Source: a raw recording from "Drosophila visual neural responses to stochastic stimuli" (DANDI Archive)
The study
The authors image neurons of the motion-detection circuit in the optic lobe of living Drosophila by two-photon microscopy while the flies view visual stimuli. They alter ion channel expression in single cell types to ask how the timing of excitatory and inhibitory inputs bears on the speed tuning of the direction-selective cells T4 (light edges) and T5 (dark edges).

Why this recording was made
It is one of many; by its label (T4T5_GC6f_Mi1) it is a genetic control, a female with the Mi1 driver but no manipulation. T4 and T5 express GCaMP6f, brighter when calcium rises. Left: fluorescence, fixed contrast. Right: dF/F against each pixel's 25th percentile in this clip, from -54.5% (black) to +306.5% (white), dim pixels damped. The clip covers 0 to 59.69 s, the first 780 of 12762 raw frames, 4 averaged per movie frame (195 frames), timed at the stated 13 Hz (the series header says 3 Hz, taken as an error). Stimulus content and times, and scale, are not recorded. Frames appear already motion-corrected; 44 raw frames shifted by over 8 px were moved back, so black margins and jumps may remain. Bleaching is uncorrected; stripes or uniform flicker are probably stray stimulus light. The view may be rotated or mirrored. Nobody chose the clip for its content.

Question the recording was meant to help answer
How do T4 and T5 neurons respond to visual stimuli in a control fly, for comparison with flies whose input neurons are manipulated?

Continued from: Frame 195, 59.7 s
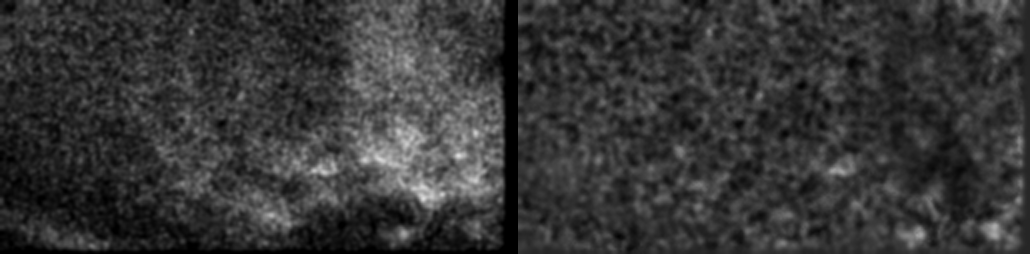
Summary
T4 and T5 compare differently timed excitatory and inhibitory inputs, so that light edges (T4) or dark edges (T5) moving in one direction raise their calcium. In this minute their arbors respond in four travelling waves, each during a slow change of the even background that is probably stray stimulus light. As the background rises, activity begins near the probable lobula plate at 11.4 s and runs along the dimmer band to its far end by 13.8 s, exceeding 300% dF/F. As it falls, a second response starts near the plate at 23.4 s and reaches the far end at about 25 s. At the next rise the order reverses: activity runs from the far end at 32.9 s to the plate end at 35.1 s. At the next fall it again runs toward the plate, from about 45 s at the far end to 47.1 s.

Between waves the arbors rest. Brain displacements at 12 to 13, 15 to 17 and 21 to 23 s, and smaller repeated ones later, produce dF/F at tissue edges that is not activity. A rise at 59.7 s may begin a fifth response.

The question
The movie answers it in part. It shows that T4 and T5 arbors in this control fly respond with local calcium rises that pass along the retinotopic map in about 2 s, when the screen apparently brightens (12.0 to 13.8 and 32.9 to 35.1 s) and when it darkens (23.4 to 24.9 and 46.5 to 47.7 s). Three other control flies respond at nearly the same times, with the same reversal between the first and second pair, so the responses are very probably visual. Light and dark edges moving first one way and then the other would explain this; comparable work uses such edges at 20 degrees per second (PMC13211874). The stimulus itself is inferred, not recorded. Direction selectivity and speed tuning cannot be measured, because all subtypes share one indicator, each stimulus is seen once, and the first wave overlaps brain movement.

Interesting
1. Light and dark responses favour different arcs. The inner arc near the plate rises by about 70% in both dark responses but 17 to 29% in the light ones; the middle of the outer arc rises by about 180 and 28% in the light responses but at most 15% in the dark ones. T4 dendrites in medulla layer 10 and T5 dendrites in lobula layer 1 would fit. I am moderately confident, since the far end separates them less well. Labelling T4 and T5 separately would test it.

2. The probable lobula plate rose by about a quarter to a third at 13.5 and 24.6 s, but stayed within a few per cent of baseline when the waves ran the other way. Terminals preferring one direction could lie in this plane. Confidence is low, because refocusing after movement raised the plate by about 16% at 17.8 s without any wave. Repeats in a still fly, with a calcium-insensitive marker, would decide.

3. The first light response was about three times as strong as the second. Direction-tuned subtypes may be unevenly sampled, responses may adapt, or arousal accompanying the brain movement at 12 s may have boosted it. I cannot choose between these. Repeated trials in shuffled order with body video would separate them.

